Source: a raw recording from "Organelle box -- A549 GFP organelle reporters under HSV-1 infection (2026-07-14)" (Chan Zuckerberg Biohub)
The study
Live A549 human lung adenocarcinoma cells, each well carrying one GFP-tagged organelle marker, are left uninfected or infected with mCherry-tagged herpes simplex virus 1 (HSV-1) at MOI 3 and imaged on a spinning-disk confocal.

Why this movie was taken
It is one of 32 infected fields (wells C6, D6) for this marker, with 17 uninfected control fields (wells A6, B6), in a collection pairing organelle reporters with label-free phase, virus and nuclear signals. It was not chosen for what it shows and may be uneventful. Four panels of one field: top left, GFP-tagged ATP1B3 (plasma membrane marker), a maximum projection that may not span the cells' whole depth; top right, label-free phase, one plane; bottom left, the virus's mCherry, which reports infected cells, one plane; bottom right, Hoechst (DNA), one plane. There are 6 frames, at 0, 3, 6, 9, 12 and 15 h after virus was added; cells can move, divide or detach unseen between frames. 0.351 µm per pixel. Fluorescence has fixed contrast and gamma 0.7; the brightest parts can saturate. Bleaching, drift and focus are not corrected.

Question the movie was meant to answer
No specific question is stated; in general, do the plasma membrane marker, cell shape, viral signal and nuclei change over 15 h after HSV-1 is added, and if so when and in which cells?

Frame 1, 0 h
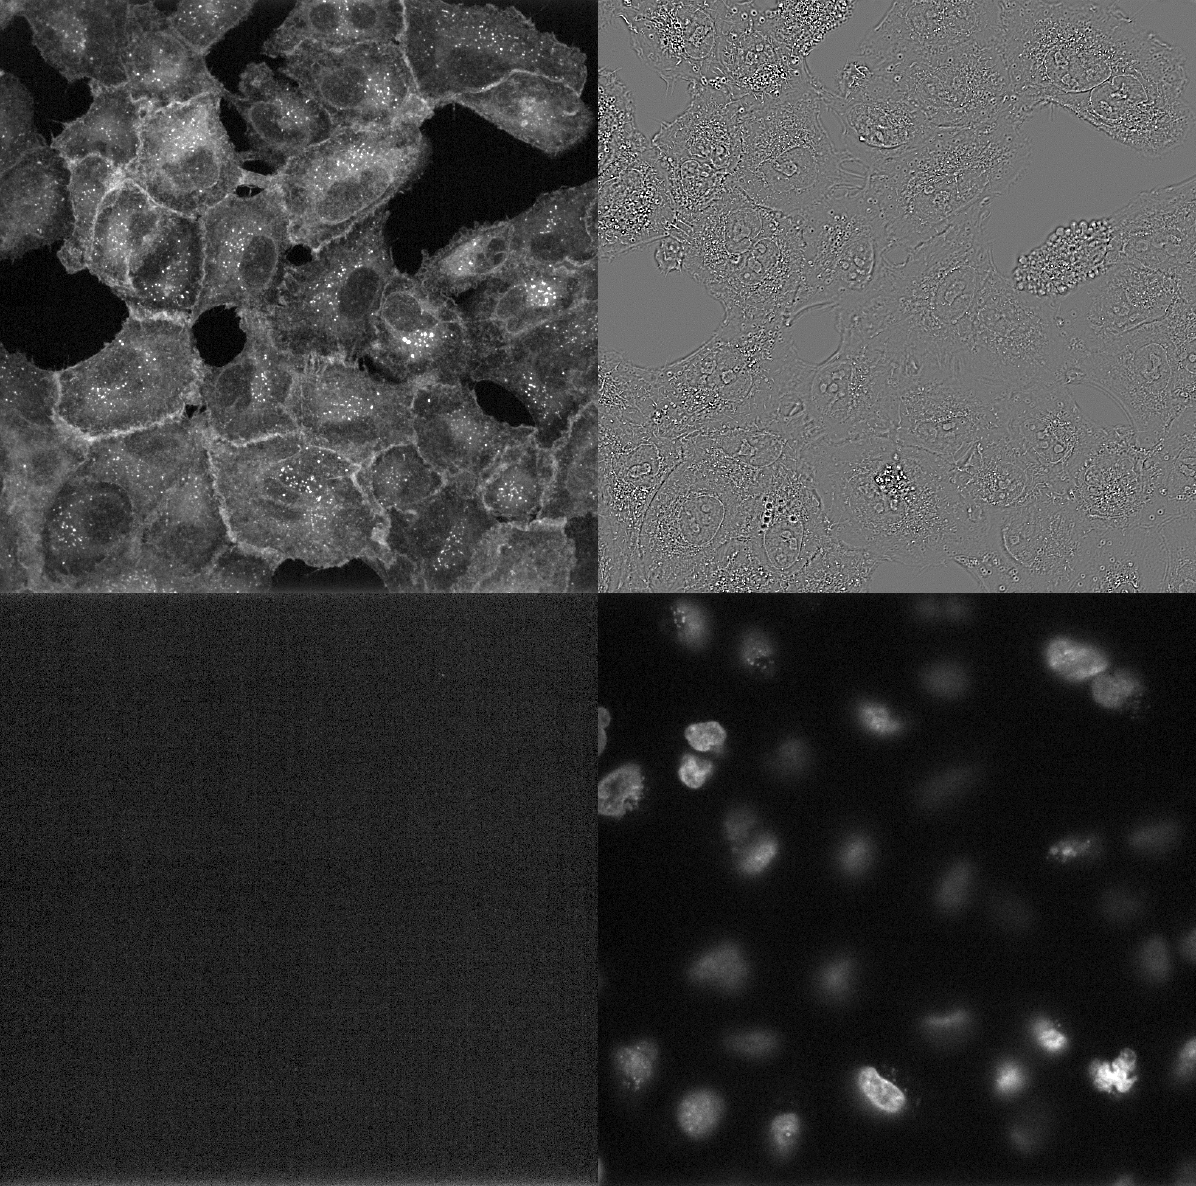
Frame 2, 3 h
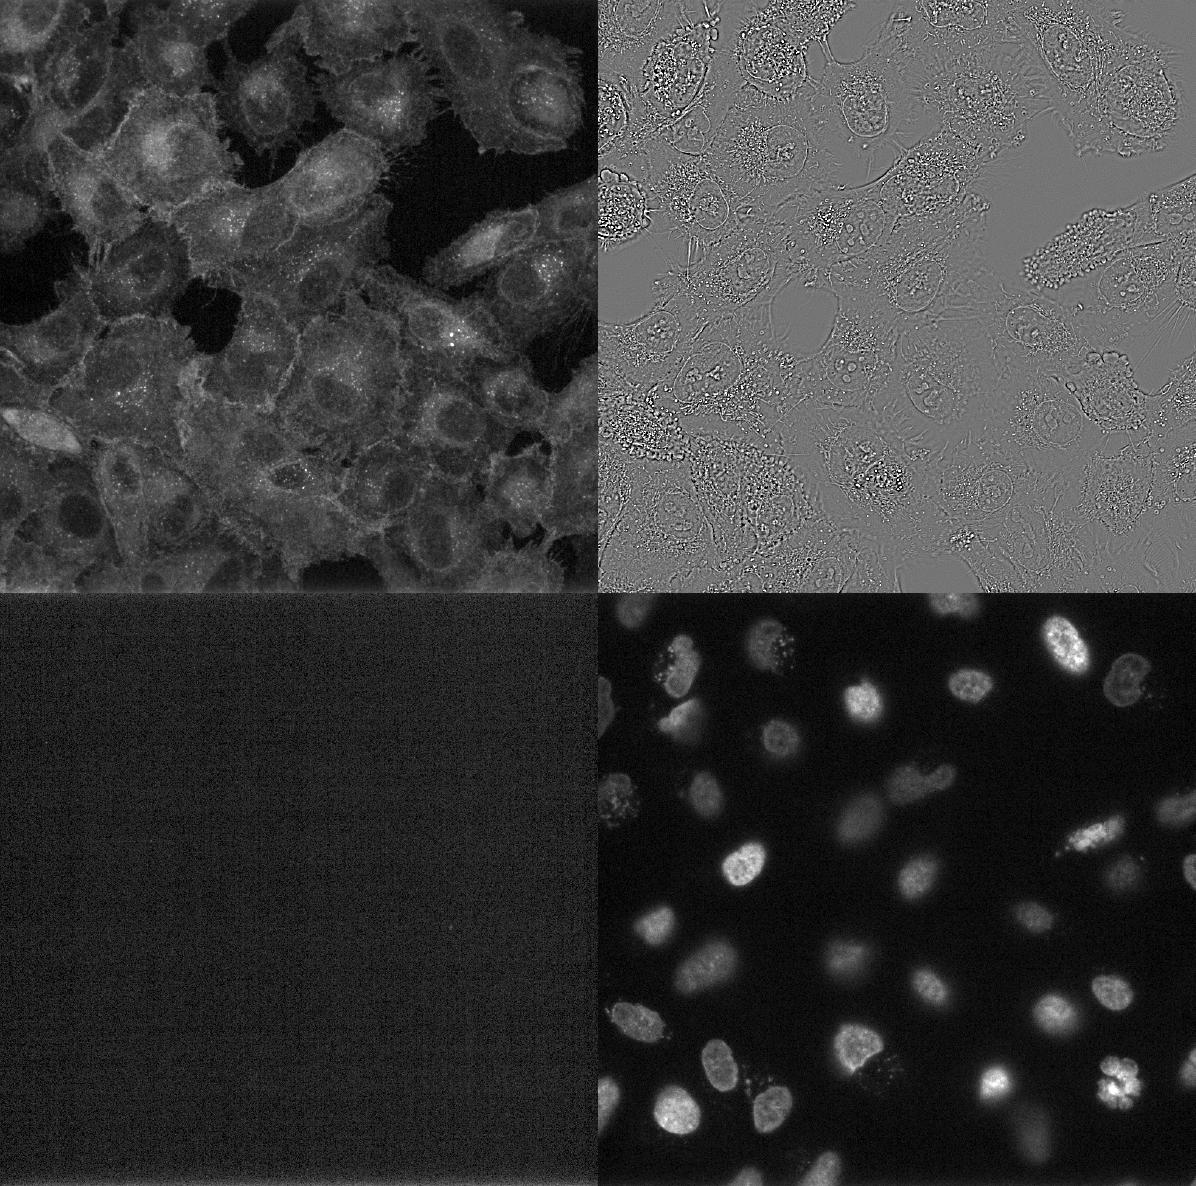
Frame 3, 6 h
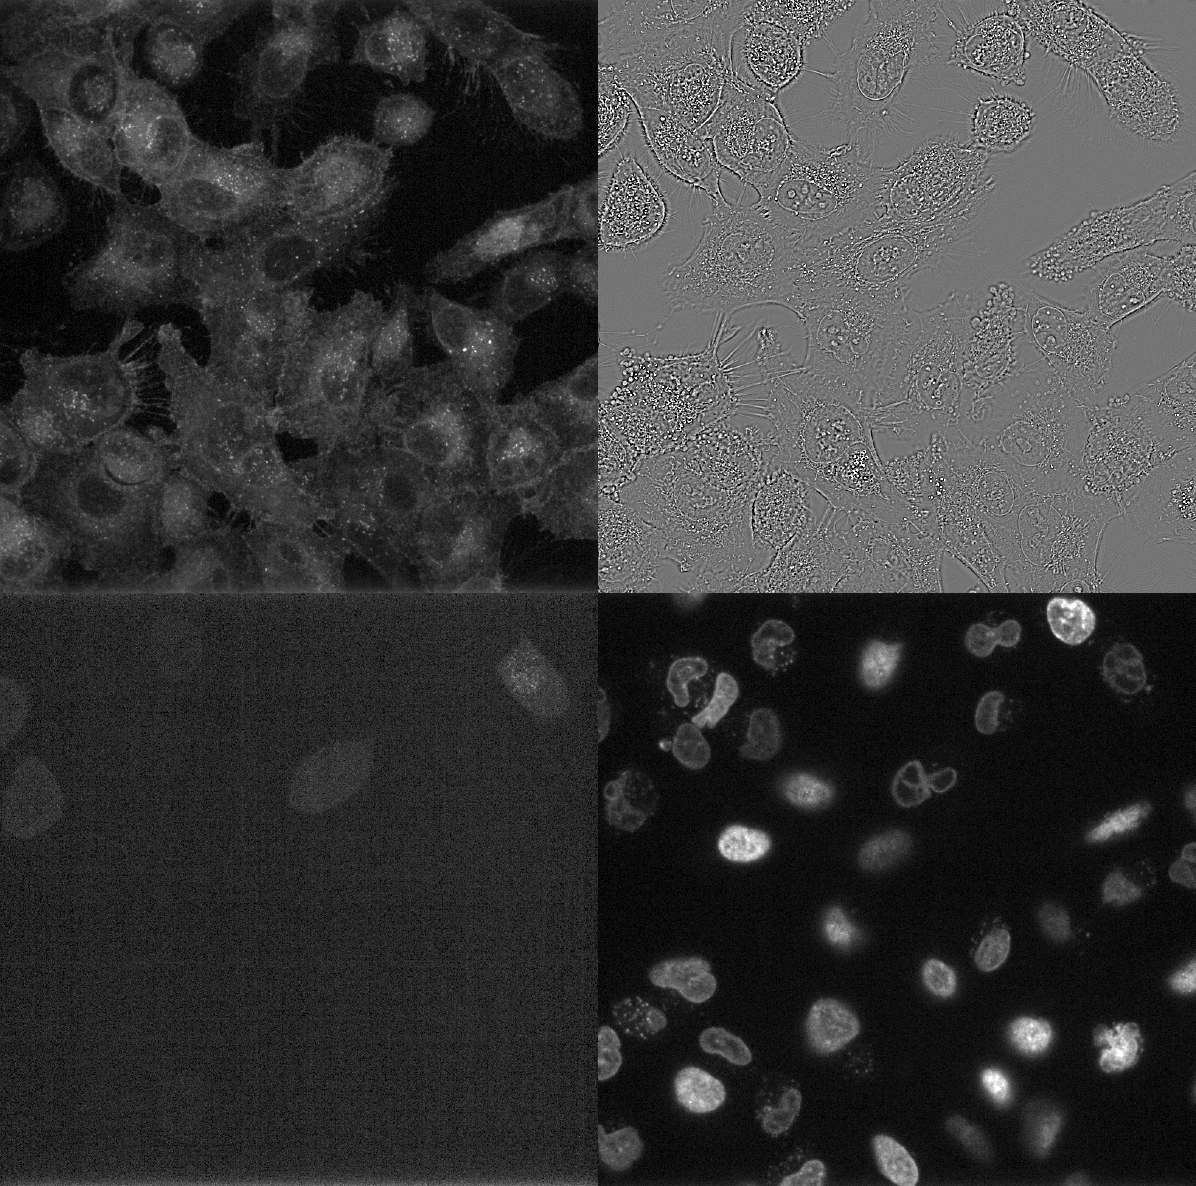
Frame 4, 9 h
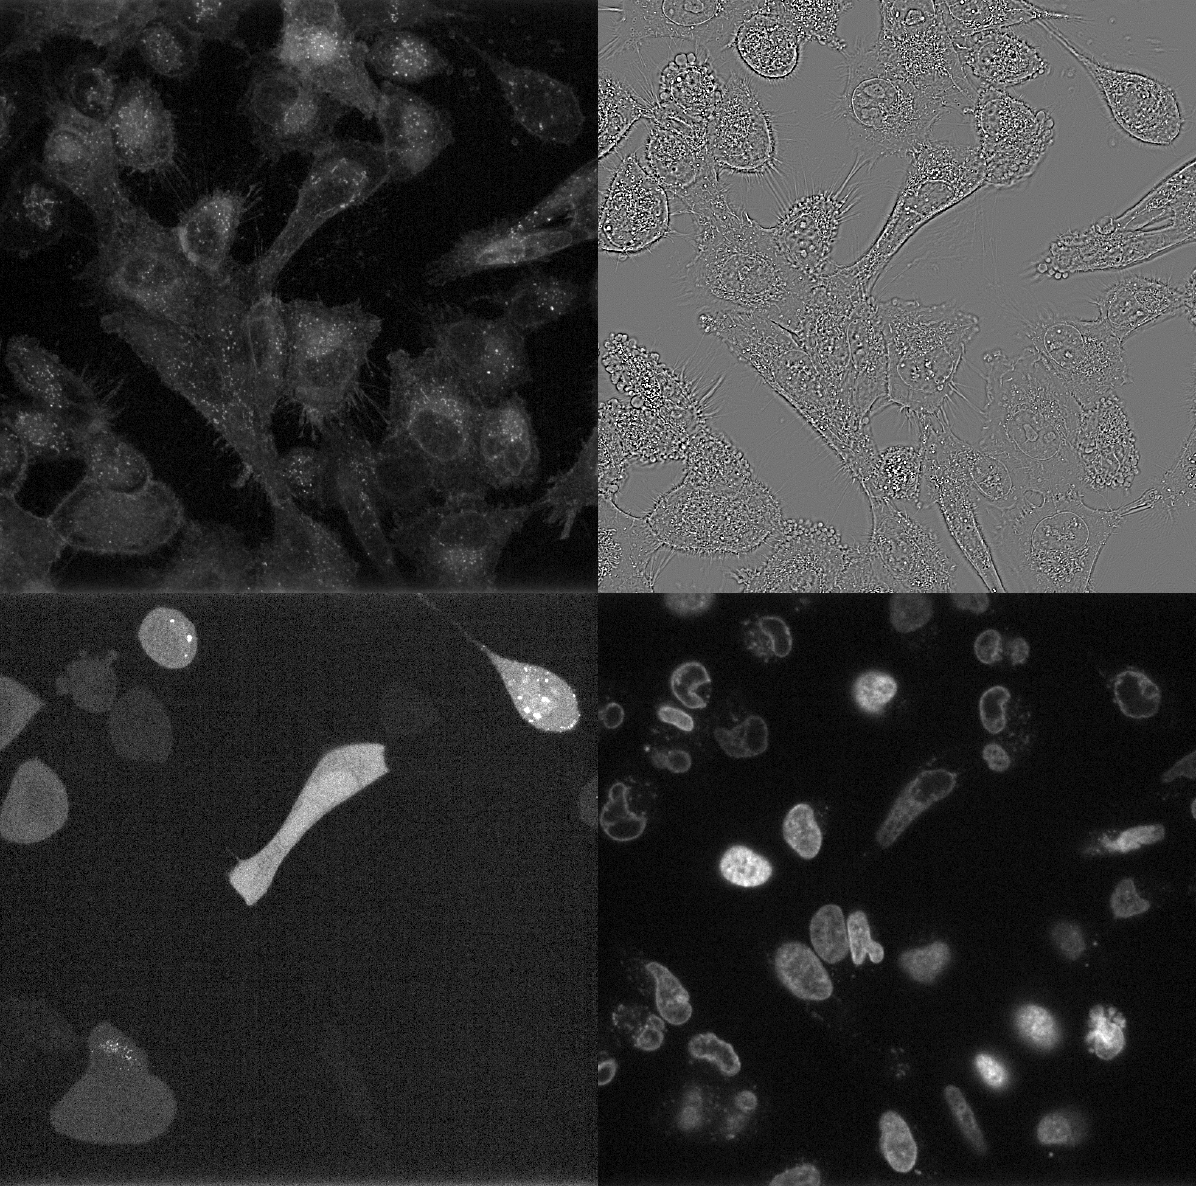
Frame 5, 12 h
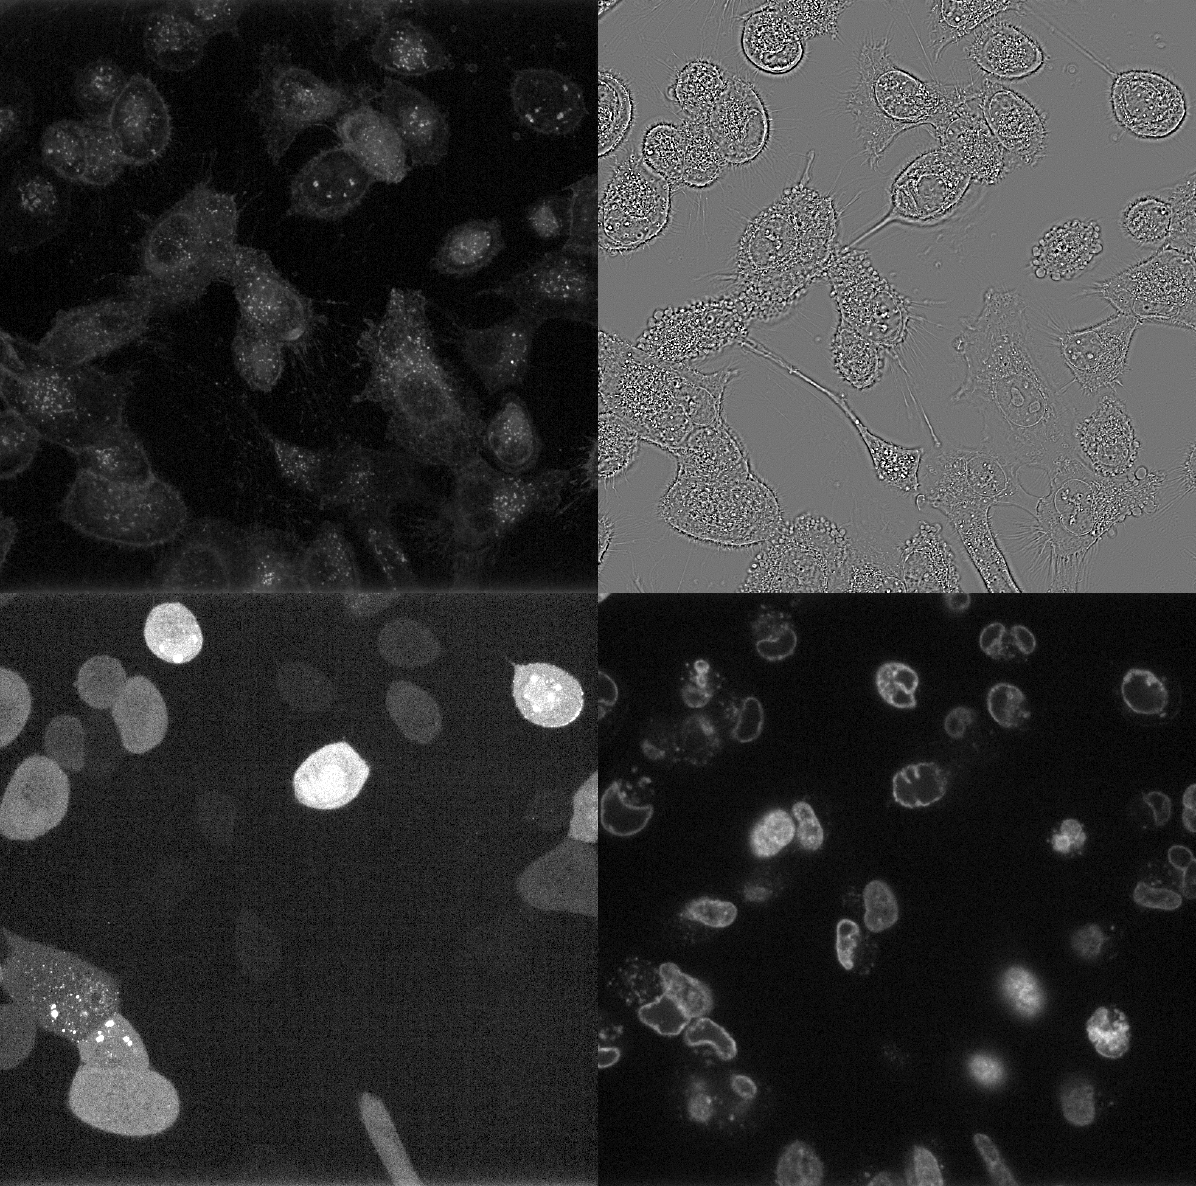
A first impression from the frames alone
ATP1B3 falls almost everywhere before viral expression is visible, and also in a cell that stays mCherry-dark with diffuse chromatin. Seen: continuous ATP1B3 borders present at 0 h are patchy and dimmer at 3 h, when no cell shows mCherry. The flat cell that keeps a bright, diffuse nucleus and no mCherry to 15 h also dims and loses its sharp margin. Earlier notes: signal around nuclei drops about 30% by 3 h here, 20-30% in other infected fields, and 0-6% in uninfected fields. Known: vhs carried in the virion degrades mRNA before new viral expression. Inference: the loss may need only virion entry, glycoprotein contact or a soluble signal rather than productive infection. That would explain why it is nearly uniform while mCherry is very asynchronous. A handling or medium difference between wells, and fewer doubled membranes as cells separate, remain alternatives. Loss of this pump subunit could also affect adhesion and ion balance.

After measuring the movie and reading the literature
Membrane marker fades before virus reporter appears
In three fields of human lung cells given herpes simplex virus, a tagged subunit of the cell's sodium pump faded early, before the virus reporter was visible (75 of 85 cells dimmed by more than a tenth in 3 h, against 38 of 83 uninfected cells), and kept fading in the few cells whose reporter never appeared; the cause was not tested.

What could not be tested comes first. No mock inoculum, inactivated virus, vhs-null virus or immediate-early marker was filmed, and infection is confounded with well. The cause of the fading is therefore inference.

What is seen is an early, continuing loss of GFP-tagged ATP1B3, a sodium-pump subunit. Between 0 and 3 h, with no cell showing mCherry, 75 of 85 linked cells in three infected fields lost more than a tenth of their signal, against 38 of 83 in three control fields. Field medians did not overlap (0.68-0.74 against 0.84-0.94), and whole-field GFP fell to 0.67-0.80 while controls kept 0.96-1.02. By 15 h infected fields held 0.10-0.15, controls 0.94-0.99. Covered area was unchanged at 3 h in the main field, so retraction is not the early cause. The maximum projection may exaggerate single cells and part of the 3 h step, but not plausibly the whole course.

Interval by interval, cells still dark lost about as much as reporter-positive cells: 0.70-0.75 against 0.65-0.72 from 9 h on, with controls at 0.94-1.00. Thirteen of 57 tracked infected cells stayed dark to 15 h and all ended at 0.51 or less, though I trust only about 5-8 of these tracks by eye. The flat cell the first reader named does fade, to about 0.4.

Several measurements cut the other way. Control B6_3 dropped early in 18 of 22 cells before levelling off, so the claimed 0-6% control drop fails. Border dimming at 3 h occurs in controls. Three of the 13 dark cells had not dropped by 3 h, dark cells kept more signal at 6 h than early-positive ones (0.58 against 0.44, p=0.043), and later onset went with less loss at 6 h (rho 0.32). The named cell kept the most of the 26 in its field at 15 h. Loss is thus weakly graded, not independent of infection. Cells are not independent replicates; there are two wells per arm.

The best guess is shutoff by incoming vhs plus turnover (vhs acts from entry: PMC7925104). Undetected early viral expression is a close rival, because this reporter is late and reporter-negative cells at similar MOI are mostly abortively infected (PMC6570482). Nothing requires a soluble signal, and tag loss is not excluded.

The nearest known result is broad plasma-membrane protein loss in HSV-1 proteomics (PMC7273502), with vhs loss of tetherin (PMC3838292). New, if anything, is the live per-cell course for ATP1B3; I found no report of it, but did not see the proteomic tables.

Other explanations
1. Early viral expression below reporter sensitivity (ICP0, pUL56 or others) drives the loss: about 25%. For: mCherry appears only at 6-15 h; graded loss at 6 h; pUL56 alters the surface by 6 h (PMC7539533). Against: similar interval rates in dark and positive cells. Not separable from shutoff here.
2. Inoculum, medium or well difference: about 12%. For: infection is wholly confounded with wells, and control B6_3 drops early in 18/22 cells. Against: infected decline continues to 15 h in both wells; controls level off by 6-9 h.
3. Projection, focus, flattening or fewer doubled membranes: about 5% as whole cause, a likely contributor to the 3 h step. For: borders dim in controls; focus of Hoechst changes from 0 to 3 h. Against: whole-field and diffuse signal fall while area is unchanged at 3 h (0.89 -> 0.90 in main).
4. Bleaching: about 1%; control whole-field GFP stays near 1.0 at the same frame spacing (exposures assumed equal).
5. Soluble signal onto uninfected cells: about 2%; no evidence.
6. Loss of the tag rather than ATP1B3: not excluded; tag design is not recorded. It cuts across all of the above.

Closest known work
Nearest: PMC7273502 (opened at passages). Same: HSV-1 hits plasma-membrane proteins hardest, all downregulated. Differs: bulk proteomics, ARPE-19; no ATP1 hit in the passages seen (tables not seen).
PMC3838292 (opened at passages). Same: a membrane protein, tetherin, is depleted through vhs. Differs: other protein, no reporter-dark cells in the passages seen.
PMC7925104 (opened at passages). Same: vhs acts from entry. Differs: RNA, fibroblasts, bulk.
PMC7539533 (opened at passages). Same: host and surface protein loss, pUL56. Differs: HaCaT bulk, largest changes late; ATP1B3 may be in unseen tables.
PMC6570482 (opened at passages). Same: reporter-negative cells are exposed. Differs: no membrane protein.
PMC13644772 (opened at passages): pUL56 removes neuronal ion channels; no ATPase passage retrieved.
Left as new: the live per-cell time course of tagged ATP1B3 and its weak dependence on reporter onset. Searches for HSV with ATP1B3 or Na,K-ATPase beta gave no report of loss.

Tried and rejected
Earlier reporter-positive cells fade sooner: not at 3 h, weakly at 6 h. Selective border loss at 3 h: not infection-specific. Bleaching, saturation (at most 0.15%), field drift, and area change as sole causes: not supported. Could processing produce it? Gamma was undone and contrast is fixed. A maximum projection reports the brightest plane, not total protein, so flattening, rounding or range loss can change single-cell values, and rings can take in neighbours; one-plane mCherry or Hoechst can mislabel a dark cell. These could account for some of the 3 h step and for some dark cells, but hardly for a fall to 0.10-0.15 in three fields with controls near 1. Fields were pre-chosen by the archive list, 3 of 32 and 3 of 17. Triangle-threshold foreground was unstable and replaced. Folder other9 was present but not opened by me and its pixels were not used.

